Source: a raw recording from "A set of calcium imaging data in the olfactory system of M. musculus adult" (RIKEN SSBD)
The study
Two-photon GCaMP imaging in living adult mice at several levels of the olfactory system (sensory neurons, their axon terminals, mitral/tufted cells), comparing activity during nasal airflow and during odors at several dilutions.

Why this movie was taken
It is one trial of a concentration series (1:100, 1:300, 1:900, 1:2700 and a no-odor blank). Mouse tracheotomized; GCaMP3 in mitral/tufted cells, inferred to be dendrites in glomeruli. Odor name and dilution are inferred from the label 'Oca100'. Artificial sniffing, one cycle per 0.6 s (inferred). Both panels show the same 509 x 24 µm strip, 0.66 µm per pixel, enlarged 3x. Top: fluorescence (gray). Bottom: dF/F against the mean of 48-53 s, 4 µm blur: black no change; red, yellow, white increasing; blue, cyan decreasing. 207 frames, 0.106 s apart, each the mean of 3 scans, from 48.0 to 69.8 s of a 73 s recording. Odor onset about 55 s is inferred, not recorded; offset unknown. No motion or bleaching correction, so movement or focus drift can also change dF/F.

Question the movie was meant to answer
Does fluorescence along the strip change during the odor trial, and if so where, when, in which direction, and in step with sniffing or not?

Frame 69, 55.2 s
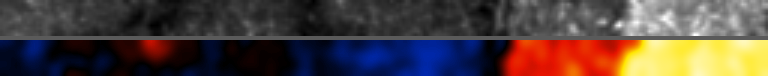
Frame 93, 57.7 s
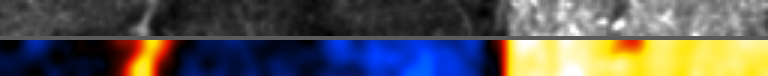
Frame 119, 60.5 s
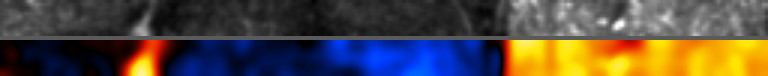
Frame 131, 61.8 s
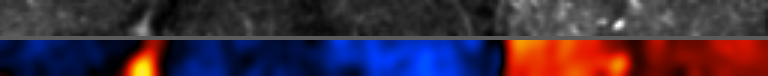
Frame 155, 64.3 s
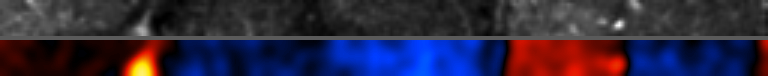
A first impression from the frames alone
Suppression removes the airflow rhythm as well as the brightness, and outlasts the first glomerulus's odor response without visible recovery. Seen: the stretch with the largest pre-odor pulses falls below its earlier range at 55.2 s, is about 24% below baseline by 56.7 s, and stays low and pulseless to 69.8 s, while regions on both sides still follow the sniff. The first glomerulus ends near 62 s and the second fades toward baseline with no sign of relief here. Inference: the suppression does not track ongoing activity in either excited neighbour, so a slow state may hold it, such as an odorant lingering as an antagonist at its receptor, adapted or hyperpolarized sensory neurons, or long-lasting inhibition. The most airflow-sensitive region being the most suppressed may mean that the drop is simply the loss of its airflow drive. Earlier notes say most of the rhythm returns after the odor at 1:2700, so persistence may depend on dose.

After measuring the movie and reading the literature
Odor silences a glomerulus's airflow rhythm for seconds
In one mouse, with one trial per dose, an odor dimmed one stretch of the olfactory bulb, probably one glomerulus, and stopped its airflow-driven calcium pulses, and at the strongest dose neither came back before the movie ended, although the neighbouring stretch's odor response had already stopped.

In one mouse, one strip and one trial per dose, the middle stretch brightens with each artificial sniff and octylamine 1:100 ends this. Rhythm falls from 0.140 of baseline to noise and stays there (0.0033 at 66-69.8 s, noise limit 0.0063), while brightness sits about 42% low. Small blocks with clear rhythm go from 27 of 27 to 4 of 27, and a rhythm of 10% strength would have been found. Landmarks are stable and borders sharp. Averaging, drift and display scaling do not account for it. The original note was wrong about the left: that neighbour is nearly silenced too.

All 4 odor trials show suppression; 3 of 4 lose the rhythm to noise during odor, 2 of 4 regain less than a quarter before the end, and only 1:100 regains nothing. Half of the rhythm returns at 61.9 s (1:2700) and 67.8 s (1:900). Depth is near its limit from 1:900, duration is not, although the sensor itself may set that limit. The blank has a dip of about 20% with rhythm kept in 27 of 27 blocks, ending near 61 s. Some of the onset effect is therefore not the odor.

In this region brightness and rhythm fall together (r 0.98-0.99), and the decay constant with the measured 0.32-0.35 s fall between pulses predicts the normal troughs. The simplest reading is that airflow-locked drive stops and calcium runs down. It is an inference, and it does not generalize: the left neighbour regains rhythm while dim at 1:100, and the second glomerulus changes rhythm largely independently of brightness.

The cause of the persistence is untested. Lingering odorant or a slow sensory-neuron state fits a duration graded by dose, and the second glomerulus's doubled late pulses. But other regions recover at 1:100, that glomerulus is not ordered by dose, and at 1:2700 its own rhythm drops. Inhibition in the bulb is about as likely: the visible excited regions alone do not set the timing, but a bright process and an actively pulsing neighbour persist, and most of the bulb is unseen. Onset timing does not separate the two.

The nearest opened paper, PMC11908152, already shows dose-dependent suppression of M/T glomeruli; PMC13116878 and PMC13066794 cover airflow-dependent basal activity and long after-effects. What is left is one region's complete rhythm loss with a dose-lengthened silence. The probable source paper was not readable and may plot it. Axon-terminal imaging in this glomerulus and repeated trials followed to recovery would decide.

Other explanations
1. Bulb inhibition. For: known in M/T glomeruli, grows with excitation (PMC11908152). Onset does not exclude it: at 1:300 and 1:100 E rises about when C starts to fall, within 0.1-0.2 s. Against the two visible excited regions as sole source: at 1:900 C regains 25% of brightness at 65.5 s while D is above +30% until 68.2 s; at 1:100 D is last above +30% at 66.8 s and C has not recovered. But D still pulses at twice its old strength and the process at x 135-160 stays +46% bright at 1:100, so ongoing activity could still feed inhibition. About 40%.
2. Lingering odorant, receptor antagonism or adaptation. For: dose-graded duration at fixed depth; enlarged late pulses in D (2.0 times at 1:100), as from residual odor. Against: D's decay is not ordered by dose (68.2, 66.1, 66.8 s); at 1:2700 D goes the other way, to 9-40% of its rhythm; E and A recover at 1:100 while C does not, so a single clearance time for all is wrong unless sensitivities differ. About 40%.
3. Valve, flow, solvent or contamination. For: the blank dip, about -20%, ending near 61 s. Against: no persistence there, 27 of 27 blocks keep the rhythm, E silent in blank. Contributes to onset; sole cause under 7%.
4. Focus shift or motion about 3% (stable landmarks, different behaviour across sharp borders). Bleaching under 1%, though F0 falls from 0.28 (blank) to 0.17 (1:100) between trials.
5. Display or indicator floor. No black clipping; a rhythm of 10% would be found, but GCaMP3 may miss activity at low calcium. Depth saturation could thus be the sensor's, not the cell's.

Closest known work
Nearest, opened: PMC11908152 (passages). M/T glomeruli in awake mice at five concentrations; suppression common, often stronger at higher dose, correlated with excitation. Same: dose-dependent glomerular suppression. Differs: in the passages read, amplitudes during odor only. Left as new here: rhythm loss together with dimming, and a silence that lengthens with dose, seen in one region.
PMC13066794 (passages): long odor-specific post-odor activity in mouse glomeruli, with suppressed units tending to rebound. Here C shows no rebound within the movie.
PMC13116878 (passages): airflow-dependent basal glomerular activity; cites M/T airflow responses in about 80% of glomeruli. No timed rhythm loss in the passages read.
PMC6597857 (passages): M/T suppression under artificial inhalation, detectability depends on baseline; notes incomplete odor clearance.
PMC7378796 (passages): sniff-locking of sensory neurons and M/T cells.
PMC7335155 (passages): antagonism in mouse sensory neurons, with mixtures.
Abstract only: PMC5676773, Drosophila receptor inhibition; PMC4585128, habituation after 30 s odor.

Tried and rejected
Drift, repeated frames, black clipping and bleaching as causes. Phase cancellation by spatial averaging: rejected in 27 blocks. Insensitivity: the positive control finds a 10% rhythm. Aliasing: each sniff spans about 5.7 frames, and each frame averages 3 scans, the same before and after. Visible excited neighbours alone: timing does not match. A purely odor-specific onset: rejected by the blank. One shared washout time: rejected by D, E and A. An earlier statement that B's recovery follows dose across all trials is withdrawn: a check's B values for the blank, 1:2700 and 1:900 are trivial because B never fell enough; only 1:300 and 1:100 are informative. Onset order of C against E was tested and cannot separate rivals.

